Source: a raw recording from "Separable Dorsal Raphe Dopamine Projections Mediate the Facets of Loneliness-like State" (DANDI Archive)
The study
The authors image central amygdala neurons in freely moving DAT-Cre mice and ask how dorsal raphe dopamine input and social isolation affect the way these neurons represent social and non-social stimuli. Sessions were run group-housed, with or without red light on the dopamine axons, and after 24 h of isolation; tdTomato-only mice are controls.

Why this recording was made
It is one of many sessions, not chosen for its content. Male C407 (dominant, group-housed) has ChrimsonR in dorsal raphe dopamine neurons; this is a red-light session. GCaMP7f brightens when neurons are active. One-photon miniature microscope, GRIN lens. Left: spatially filtered fluorescence. Right: each pixel minus its 25th percentile in this clip, lightly smoothed. The outer ring is the lens rim, which can flicker with motion; dark halos round active cells come from the filter. The clip covers 59.7 s (200 frames, each averaging 6 raw frames, about 0.3 s), starting 7.1 min into a 16 min recording, by protocol with juvenile mouse and object present. Light-pulse and approach times are not given; behaviour is not shown. Already motion-corrected; fixed contrast; scale unknown; possibly rotated or mirrored.

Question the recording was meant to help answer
How does central amygdala activity vary over time and between cells during a social test with dopamine-axon stimulation?

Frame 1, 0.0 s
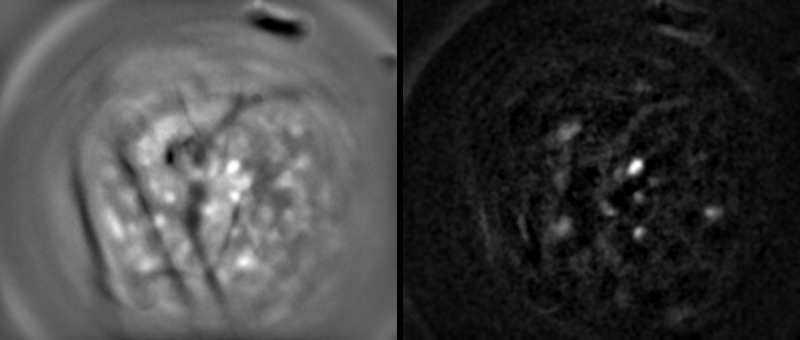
The central amygdala is a mostly GABAergic nucleus whose neurons inhibit one another and project to brainstem, hypothalamic and extended-amygdala targets, helping turn salient events into arousal, approach or avoidance. Dorsal raphe dopamine neurons send axons here. Other work shows that many of these axons can also release glutamate, so red light on ChrimsonR could excite some cells quickly while dopamine, acting through D1- and D2-type receptors, shifts excitability more slowly. The session asks how that input shapes each neuron's response to a juvenile and an object.

At this moment activity is sparse. One neuron near the centre of the field is far above its own low reference level, so calcium has probably entered during a recent burst of spikes. A few neighbours just below it and one further to the side are moderately raised, while broader, softer patches across the field probably come from out-of-focus cells or neuropil. Many cells that look bright in the filtered view, beside the dark, light-absorbing blood vessels, barely register in the difference view; their brightness reflects indicator level or steady calcium rather than a current rise. Most of the population is therefore near baseline, with no sign of a shared response. A single frame cannot link the active cells to light or social contact.

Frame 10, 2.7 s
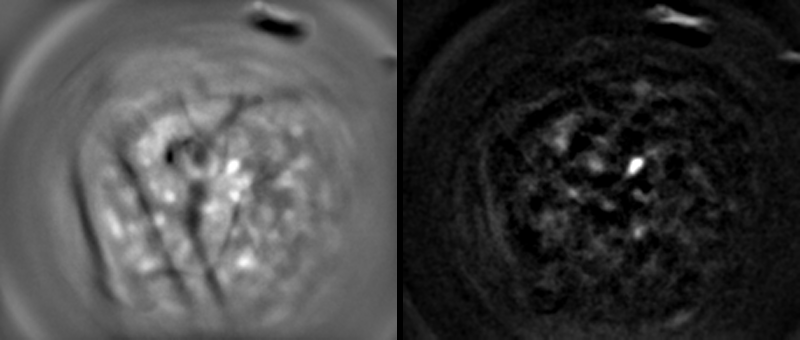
The central neuron keeps firing while several others fall silent, so these cells are not following one shared time course. It stays far above its reference level for the whole 2.7 s. Without new calcium the signal should have begun to decay, so repeated spikes are probably replenishing it, although bursts themselves slow GCaMP7f decay by about half (slice work, PMC12045362). Its brightest part is at the top of the display range, so changes in firing rate could be hidden.

Over the same interval, the neuron off to the side loses about half its signal by 1.8 s, and the soft patch on the opposite side sinks toward baseline. These declines probably reflect calcium clearance after firing slowed. The cell below the central neuron holds nearly steady, so it may still be spiking. Local inhibition could contribute to the declines, but nothing here tests that.

From about 1.8 s a patch beside the central vessels brightens, but the lens-edge structures and tissue texture change too, so a small tissue or focus shift may explain it. It is not secure evidence of recruitment by dopamine axons.

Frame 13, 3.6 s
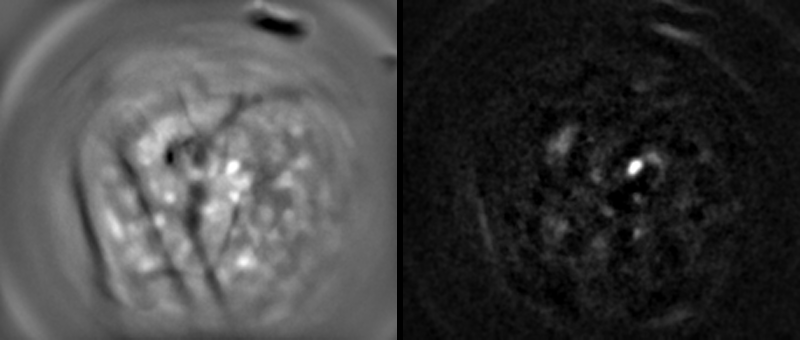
The central neuron keeps its calcium high through a fourth second, so its firing is probably still sustained. Meanwhile the patch beside the central vessels loses most of its signal between 3.0 and 3.6 s, just as the fine texture across the tissue and the lens-edge signals weaken. That shared timing strengthens the earlier suspicion that tissue or focus movement, rather than synaptic recruitment, produced much of its rise.

Two signals outlast this settling. A soft, elongated patch on the far side of the vessels stays raised, consistent with active cells or neuropil out of focus. Right against the central neuron, a faint curved region strengthens from 3.0 to 3.6 s while the background falls, so it may be a neighbour starting to fire. A process of the central cell, or residual movement beside its filter halo, could look similar. Activity thus remains confined to a few sites, with no population-wide rise of the kind a strong common excitatory drive might produce.

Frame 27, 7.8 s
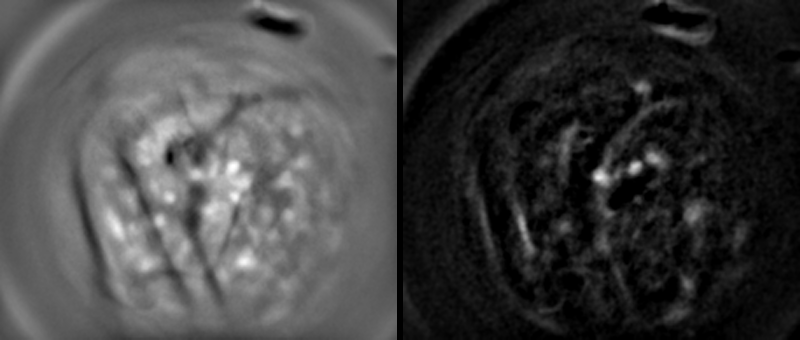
The central neuron is now winding down while its close neighbour becomes active, so the active set is changing cell by cell. The central cell's calcium falls by roughly a quarter between about 5.4 and 7.8 s. Firing that tapers would do this, but slow calcium clearance after a long, strong episode could look the same. The faint curved region beside it becomes a compact, separate spot by 4.2–5.1 s, supporting a second neuron over a process of the first. Another cell, out near the branching vessel, also rises by 5.1 s and stays raised. Inhibition of the first cell by the second could produce such a handover, since slice recordings find many local connections here, mostly one-way (PMC5364643), but the two central cells overlap for seconds.

From about 6 s, vessel margins and the lens-edge mark brighten together, so movement is the likelier cause than a vascular or neural response. It also makes the central cell's later dimming, the bright spot at the vessel margin and the late patch on the far side less certain. The first two rises preceded most of this shift, so they are the firmer evidence of new firing.

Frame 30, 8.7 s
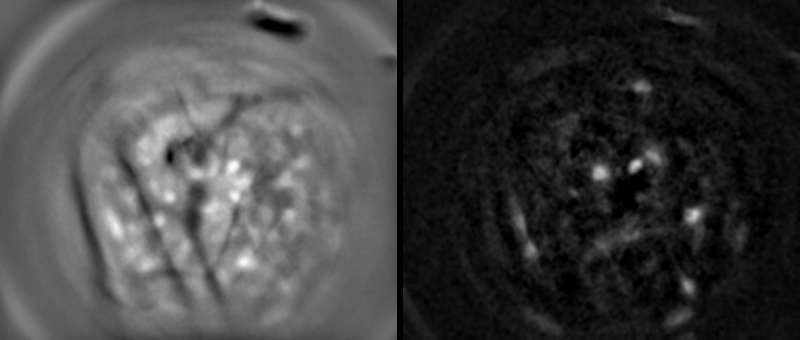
Several well-separated neurons climb together as the tissue settles, so activity is spreading over more sites but is still confined to a small subset. Vessel margins and the lens edge lose most of their signal over 0.9 s, yet the spot at the central vessel margin stays bright and becomes rounder. This makes a firing neuron more likely there than the earlier note allowed, with vessel movement adding to its signal at 7.8 s.

On the side away from the long vessels, a soft patch brightens and tightens into a cell-sized spot by 8.4 s, and a second cell further below it brightens too. A compact spot at the lower end of the outer long-vessel streak climbs over the same second. All three keep rising while motion-linked signals fall, so new spiking probably contributes, although a return to focus could sharpen them too. Their parallel rise across the field allows for some shared input. The central pair and the cell near the branching vessel change little, however, so any shared drive reaches only some cells, and its source cannot be identified. A faint arc below the centre is too diffuse to assign to cells.

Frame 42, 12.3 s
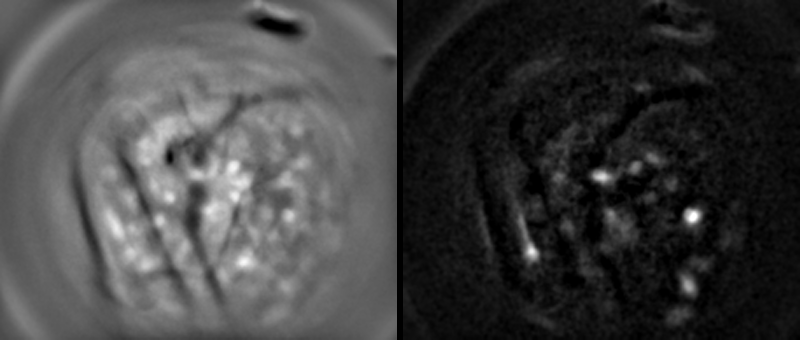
Activity is shifting again from the central pair to other neurons, each on its own time course. The neuron on the side away from the long vessels climbs from 8.7 to about 11 s, then stays bright through 12.3 s. It keeps its compact shape while the lens-edge signal flares and fades, so sustained spiking fits better than the refocusing considered earlier. The cell further below it follows, levelling off around 10.5 s. The spot at the central vessel margin also builds until about 11 s without following those flares, further supporting a neuron there, and the compact spot at the end of the outer long-vessel streak does the same, so it too is probably a neuron.

Meanwhile the central pair fades gradually, and the cell near the branching vessel sinks almost to background by about 11.7 s, probably as firing slows and calcium is cleared. Inhibition from newly active cells is possible but untested.

By 12.3 s the branching and long vessels darken and the lens-edge mark changes shape. Tissue or focus movement is likely, though vessel dilation could add to it. The vessel-margin spot's flattening, the streak itself and the new faint patches are therefore uncertain as neural events.

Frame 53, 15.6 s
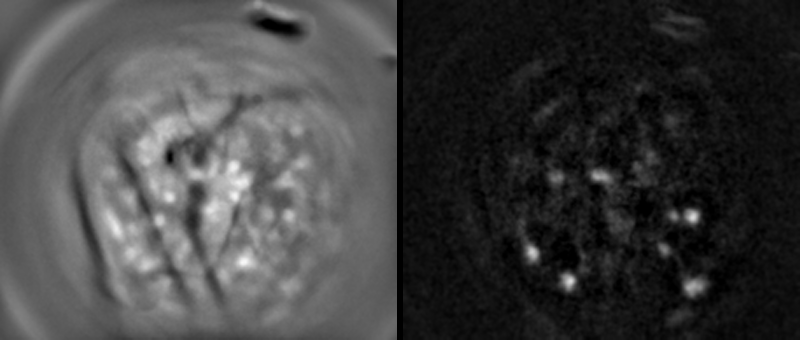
New neurons join while the central pair goes quiet, so the active group keeps turning over. A compact cell near the upper long vessels builds from about 12 s. By 13.5 s a cell below and inward of the bright side neuron has lit up within about 0.6 s, with a short tail that may be a proximal dendrite, and a neuron between the long vessels has begun a slower climb that continues to 15.6 s. The tailed cell then slowly fades, as expected after a brief burst, whereas the long climb suggests continued spiking. A cell touching the bright side neuron follows from about 15.0 s.

The last of these rises as vessel and lens-edge signals settle, so movement is an unlikely cause. Settling also leaves the outer long-vessel spot compact while its streak fades, as expected for a neuron beside a shifting vessel edge. The vessel-margin cell dims yet stays active.

The tailed cell and the long-vessel neuron, on opposite sides of the field, start within about half a second of each other, so they could share an input. The other onsets come about a second earlier and two seconds later, which argues against one fast excitation of the whole group. Slow dopamine modulation or separate inputs could both fit.

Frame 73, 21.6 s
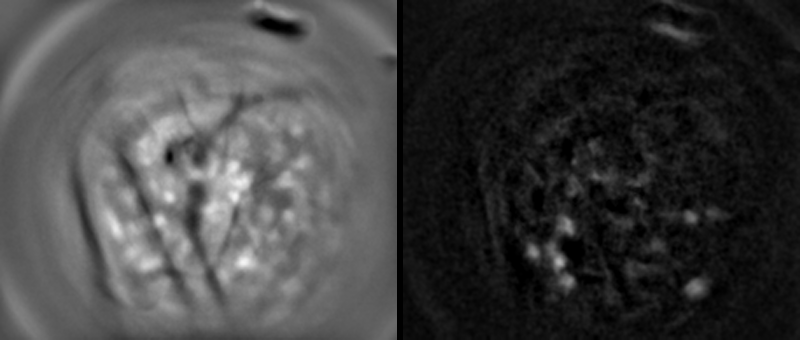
Activity is passing between neighbouring neurons in two local clusters while the rest of the field stays near baseline. The neuron between the long vessels peaks near 16.5 s and then fades slowly. A cell just above it emerges at 17.7 s and strengthens until about 20 s; because it grows as its neighbour dims, scattered light from that neighbour is unlikely, and separate firing fits better. Beside the bright side neuron, the touching cell peaks by 16.5 s and fades, while another on its opposite flank returns from about 17 s and then weakens. That flank cell sits where the faint side neuron was at the start, so the active set is partly drawn again from cells used before. Shared local input could favour such clusters, but their staggered onsets suggest cell-specific drive or excitability.

The neuron below this side cluster holds level until about 18 s, probably through repeated spiking, and has lost roughly a third of its signal by 21.6 s. The tailed cell has faded nearly to baseline. The vessel-margin cell declines to a weak remnant, with a small recovery near 19.5 s. At 21.6 s another compact spot joins the long-vessel cluster, but vessel and lens-edge signals change too, so its firing is unproven.

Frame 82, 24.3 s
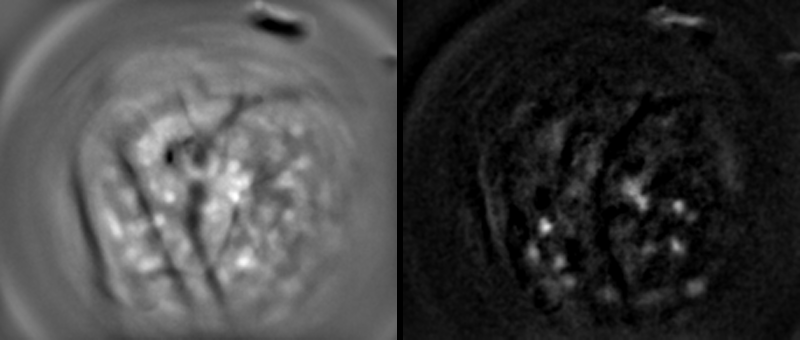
Neurons join at several sites over about two seconds while earlier ones fade, so the active group is widening as well as turning over. A cell between the side cluster and the neuron below it appears at 22.5 s, strengthens by 23.4 s and stays raised, as expected if spiking continues. At the upper end of the long-vessel cluster, one spot fades within about a second as another beside it climbs from about 22.5 s to 24.3 s. Both are visible at 22.8–23.4 s, so two cells fit better than one shifting.

By 24.0 s another compact cell lights up against the side neuron, and a patch at the centre has brightened. This patch lies below the first central neuron, which is now silent, so different cells are becoming active there. The rise began by about 22 s, before the vessels darkened sharply, so firing is plausible, but later movement or vessel dilation could add to it. The neuron below the side cluster dims slowly. Three distant onsets now fall within about half a second, so partly shared input is possible, but others are staggered and no light timing is available.

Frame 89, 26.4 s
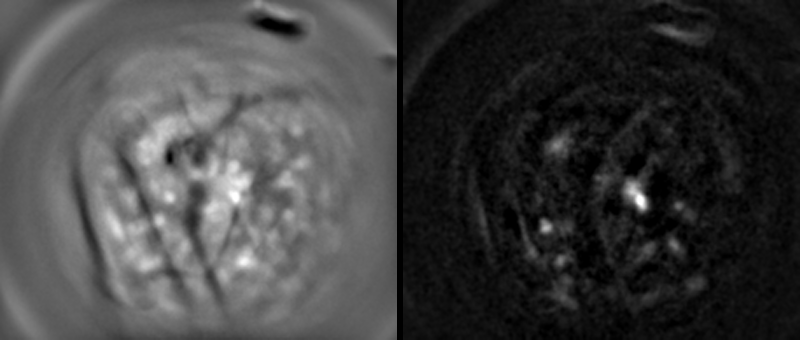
Two central neurons not prominent before are now strengthening while most other active neurons wind down, so activity is narrowing toward the centre. They lie just below the neuron that led at the start, which stays silent, so the central territory has passed to a different pair. The lower of the two brightens steadily from 24.6 to 26.4 s and overtakes its partner, which rises more slowly. This rise continues after the dark vessel band fades by about 25.2 s, so it strengthens the case for spiking over movement or dilation. The cells' unequal growth suggests separate drive or excitability even between close neighbours.

The top cell of the long-vessel cluster, the side cluster and the neurons below it fade mostly after 25.2 s. Their firing has probably slowed. Inhibition from the central cells could contribute, but tissue movement could too: a streak reappears along a long vessel, drawing out the signal of a once-compact cell there, and the lens-edge mark changes.

A soft patch beyond the central vessels gathers into a rounder spot by 25.8 s, perhaps a deeper active cell, though a focus shift could do the same.

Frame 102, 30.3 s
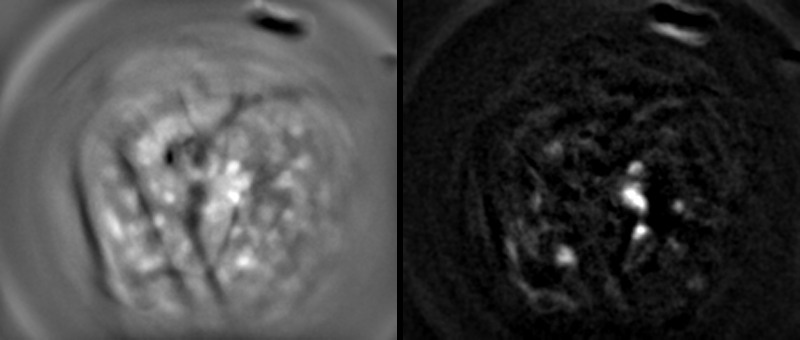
The central activity is growing into a larger local group, partly by calling back cells that were active at the start. The upper cell of the new pair strengthens to match its partner. A neuron just below the pair emerges by 27.6 s and climbs until about 30 s, at the site of the faint lower cell seen in the first seconds. Just above the pair, the neuron that led at the start reappears by about 28.8 s after several silent seconds and is still climbing. Near the long vessels, the upper cell fades as a lower one builds from about 28 s, and a side-cluster cell revives around 28.2 s, then dims slightly.

Most of these rises precede the lens-edge flare at 30.3 s, so renewed spiking is more likely than movement. The flare may sharpen the thin line below the group. Several rises overlap over about 2 s, so partly shared input or slow modulation is possible, but other cells fade meanwhile, arguing against uniform excitation. The dark zone beside the central pair is probably largely filter halo, not evidence of inhibition.

The soft patch beyond the central vessels declines gradually, as expected if firing there is slowing.

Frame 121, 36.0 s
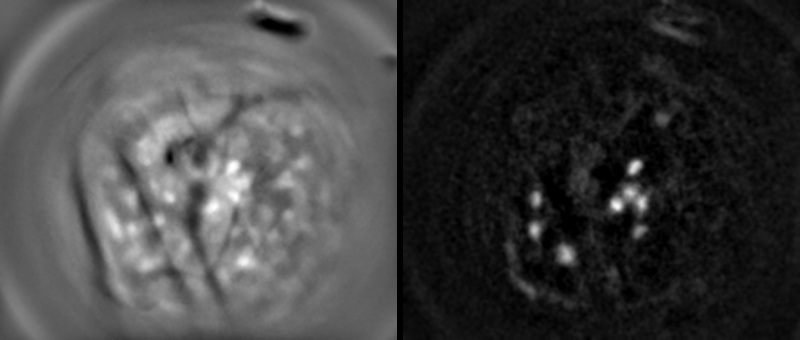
Activity is settling into two local groups, one central and one between the long vessels, while the side cluster falls quiet. In the central group, the returning neuron above the pair strengthens until about 33 s and stays bright as the lens-edge flares come and go, so sustained firing fits better than sharpening by movement. A neuron on the pair's vessel side appears around 30.9 s and builds through 36 s. Meanwhile the pair and the cell below it dim over several seconds, probably as their firing slows.

Near the long vessels, two cells above the already active lower one build on different schedules. One climbs quickly from about 30.5 to 34 s and then holds, while the one above it creeps up through the whole interval. Activity is therefore shared there rather than handed over. Shared local input or slow modulation could support such coactivity, but the unequal rises there and the opposite trends among central neighbours still point to cell-specific drive. The dark zone shrinks as the pair dims, as expected of a filter halo. A faint distant cell appears at 35.1 s, beyond the central group.

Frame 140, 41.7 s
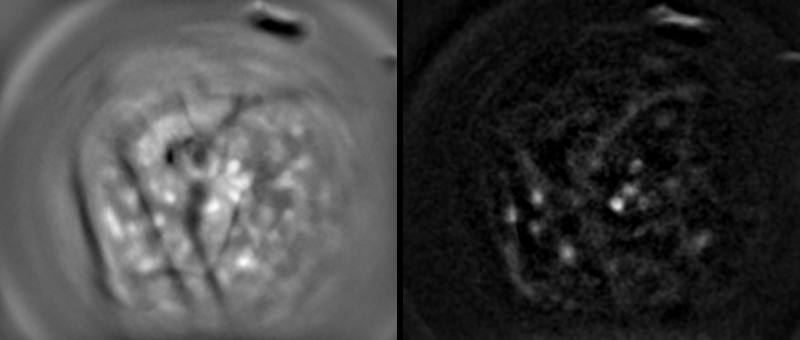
The central group is winding down around one persistent neuron, and the long-vessel group is fading with it. The vessel-side cell peaks near 37–38 s and loses only about a fifth of its signal by 41.7 s, so it is probably still spiking. Its neighbours dim much more: the cell below is almost gone by 39–40 s, and the others sink over about 5 s. The neuron that led at the start fades at nearly the same pace as it did after its first episode, so this rate may reflect calcium clearance as much as tapering spikes. The long-vessel cells also decline gradually, and unequally. Loss of a slow shared drive or spike-frequency adaptation could explain this parallel fading, but the steadier cell argues against a uniform withdrawal of input or a simple focus loss.

On the side away from the long vessels, a separate neuron appears by 39.0 s, peaks near 40.2 s and then weakens, consistent with a brief burst. The compact spot at the outer long vessel from 40.8 s is less certain, because vessel edges brighten too.

The dark zone beside the central group deepens and extends along the branching vessel at 36.9–37.8 s without matching brightening there, so vessel movement contributes more than the earlier halo explanation allowed.

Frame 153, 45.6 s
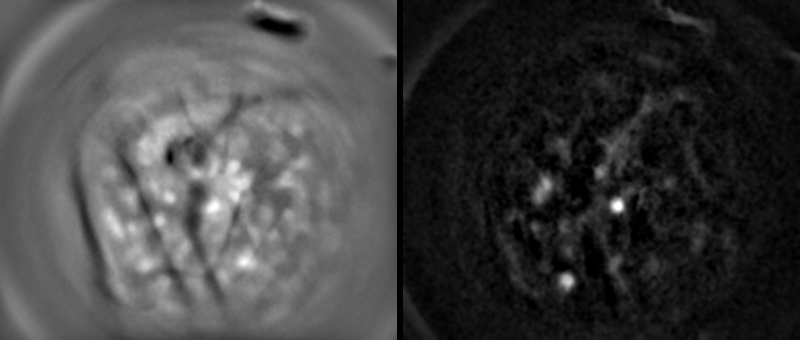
Activity is narrowing to one persistent central neuron while the long-vessel group hands over to other members. The vessel-side central cell recovers from its dip near 41 s to full brightness by about 45 s, so its firing has probably picked up again, while its neighbours keep sinking. A cell on their far side appears by 42.3 s and fades gradually, consistent with a brief burst.

Near the long vessels, the lower cell dims as another, just beyond it, emerges by 43.2 s and climbs through 45.6 s. Both are visible together, so separate neurons fit better than one shifting. The riser is the same neuron that led this cluster at 14–17 s, so the turnover is reusing a cell rather than adding a new one. The upper cell's signal lengthens from 42.9 s and becomes two-lobed; it outlasts the vessel streak that crossed it, favouring an adjacent neuron joining. Local inhibition could drive this turnover, as could separate inputs.

At 45.6 s, vessel streaks and dark bands appear as the lens edge changes. The spot beside the branching vessel has been rising since about 43.5 s, at or next to the site of the earlier vessel-margin neuron, so firing is plausible, but movement could add to it.

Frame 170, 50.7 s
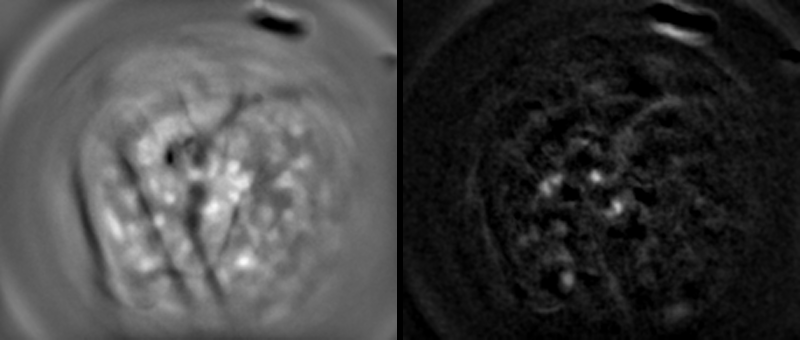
The persistent central neuron is weakening as the cell beside the branching vessel strengthens, so the balance of activity is moving again. That cell tightens into a compact spot by 48.9 s and stays raised while the vessel streak weakens and returns, so real firing there is more likely than movement alone. The two overlap for seconds, so this is not a clean switch.

The central neuron stays bright until about 48.9 s, then drops to roughly 60% of its peak by 50.7 s. Its outline breaks up there as the lens edge flares, so tissue movement exaggerates the loss to an unknown degree. Near the long vessels, the lower neuron dims steadily over 5 s. It is fading at about the pace it did after its earlier episode, so its firing has probably slowed or stopped and calcium is being cleared. The upper two-lobed signal softens, then sharpens with the movement, so renewed firing there is unproven.

A soft patch at the field's periphery is faintly visible by 48.9 s, before the strongest flare, and may be an out-of-focus active cell. The activity remains sparse and staggered.

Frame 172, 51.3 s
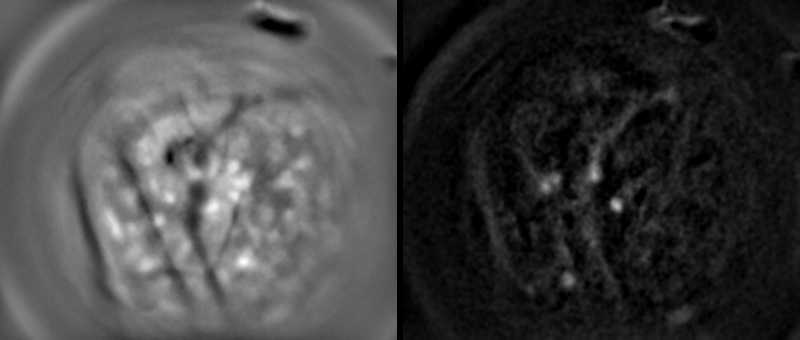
The same few neurons stay active through a tissue shift, with no clear new recruitment. Between 51.0 and 51.3 s the lens-edge flare collapses while bright streaks appear along the branching and long vessels. A change this fast and shared fits brain movement better than vessel constriction or calcium entering a dendrite, so the tail now running from the branching-vessel cell is probably a vessel margin. The cell body itself was compact and bright before the streak formed, which still supports real firing there.

The persistent central neuron regains a compact outline at about the same reduced level, so movement broke up its shape but does not clearly explain its dimming; some spiking probably continues. The two-lobed pair and the lower neuron near the long vessels also keep their signals, though small dimming cannot be separated from the shift. The soft peripheral patch survives the end of the flare, making an out-of-focus active cell somewhat more likely.

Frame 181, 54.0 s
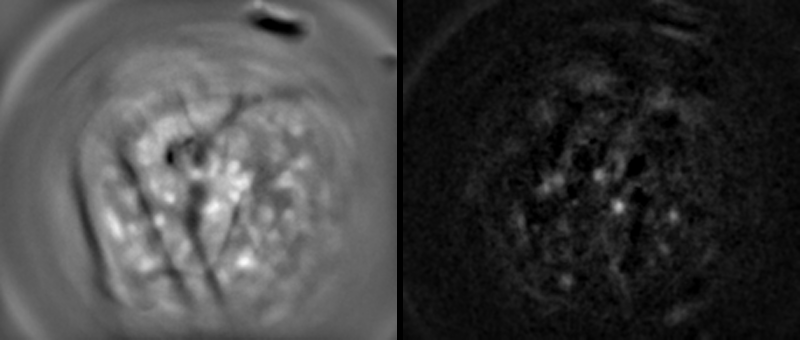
One neuron fires briefly while the established few stay active, so activity remains sparse and cell-specific. On the side away from the long vessels, a compact cell emerges by 52.8 s, peaks around 53.1–53.4 s and is already dimmer at 54.0 s. This fast rise and prompt decay fits a short burst of spikes, and it began while vessel and lens-edge signals were quiet, so movement is an unlikely cause. It is the same cell that fired beside the bright side neuron at 15–17 s. This time that neighbour stays silent, so the two are not bound into a fixed group.

The same quiet period clarifies older signals. The branching-vessel cell keeps its compact body after its tail vanishes, confirming that the tail was a shifting vessel margin. The persistent central neuron holds at about 60% of its peak through the calm seconds, so its firing is probably reduced but continuing. Near the long vessels, the two-lobed signal separates into two spots, supporting two neighbours, and these and the lower neuron dim slowly, probably as firing slows.

By 54.0 s, dark patches deepen around the central cells without those cells brightening, which suggests renewed tissue movement rather than inhibition.

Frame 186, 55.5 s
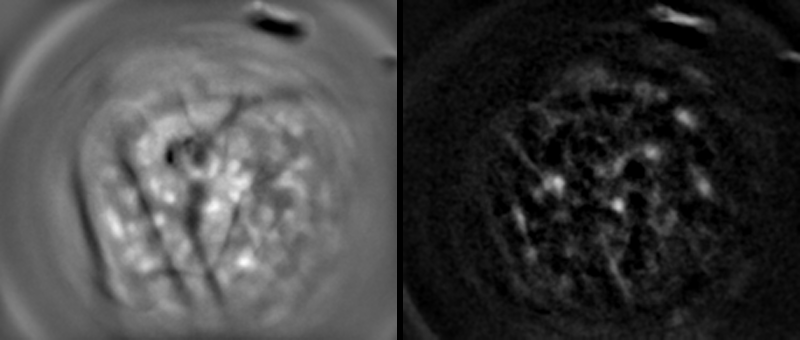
Up to three sites on the side away from the long vessels join the active set over about a second, while the persistent central neuron stays bright, probably still spiking. The outermost, beyond the branching vessel, first shows at the end of a vessel-margin streak at 54.3 s. It then outlasts the streak and becomes compact by 54.6–54.9 s, so a firing neuron is likely. A second, between it and the central group, emerges by 54.9 s at or beside the site of the early central neuron's first partner, so that cell may be active again. An elongated third strengthens in parallel, but lens-edge and vessel signals rise too, so movement or refocusing could contribute to both.

These closely spaced onsets could reflect partly shared input, though without light or contact times this stays a guess. The tailed cell of 13 s also flickers at 54.0–54.6 s. Elsewhere, the briefly firing side neuron has lost about a third of its signal by 55 s, supporting a short burst, and the lower long-vessel neuron nearly fades out. One lobe of the two-lobed pair brightens strongly, but vessel streaks beside it make renewed firing uncertain. The branching-vessel cell weakens and blurs into a curved streak, so its dimming is also unproven.

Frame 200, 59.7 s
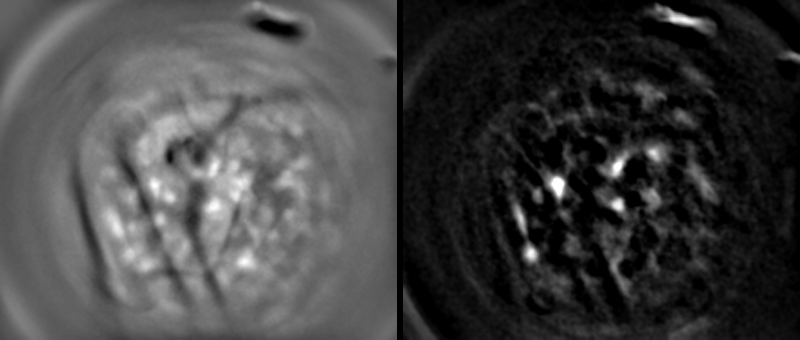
One of the two neighbours at the top of the long-vessel cluster becomes strongly active and now dominates the pair. It climbs steeply to the top of the display range by about 57 s and holds there, probably through sustained spiking. This strengthens the case for the renewed firing left uncertain in the last note. Its partner changed far less at first and can no longer be separated from its glare, so whether the partner fell silent is unknown.

The elongated central site builds to the end, most steeply before about 58 s, making an active neuron more likely. The early central neuron's old partner site keeps brightening, whereas the outermost cell fades after about 56.4 s, probably as its burst ends. The persistent central neuron holds level until about 58 s, then rises back close to its earlier peak.

The lens-edge and vessel signals intensify from 57.0 s and stay high, and tissue texture and many sites brighten together. A lasting tissue or focus shift explains much of this, so it is not good evidence of population-wide excitation. It also clouds the late central rises and the faint patch beside the central group. The spot on the outer long vessel sits where a neuron was active from 7 s, so renewed firing there is plausible.

Over the minute, activity stays mostly sparse, staggered and cell-specific, with several neurons used more than once. Its link to light or social contact remains unknown.

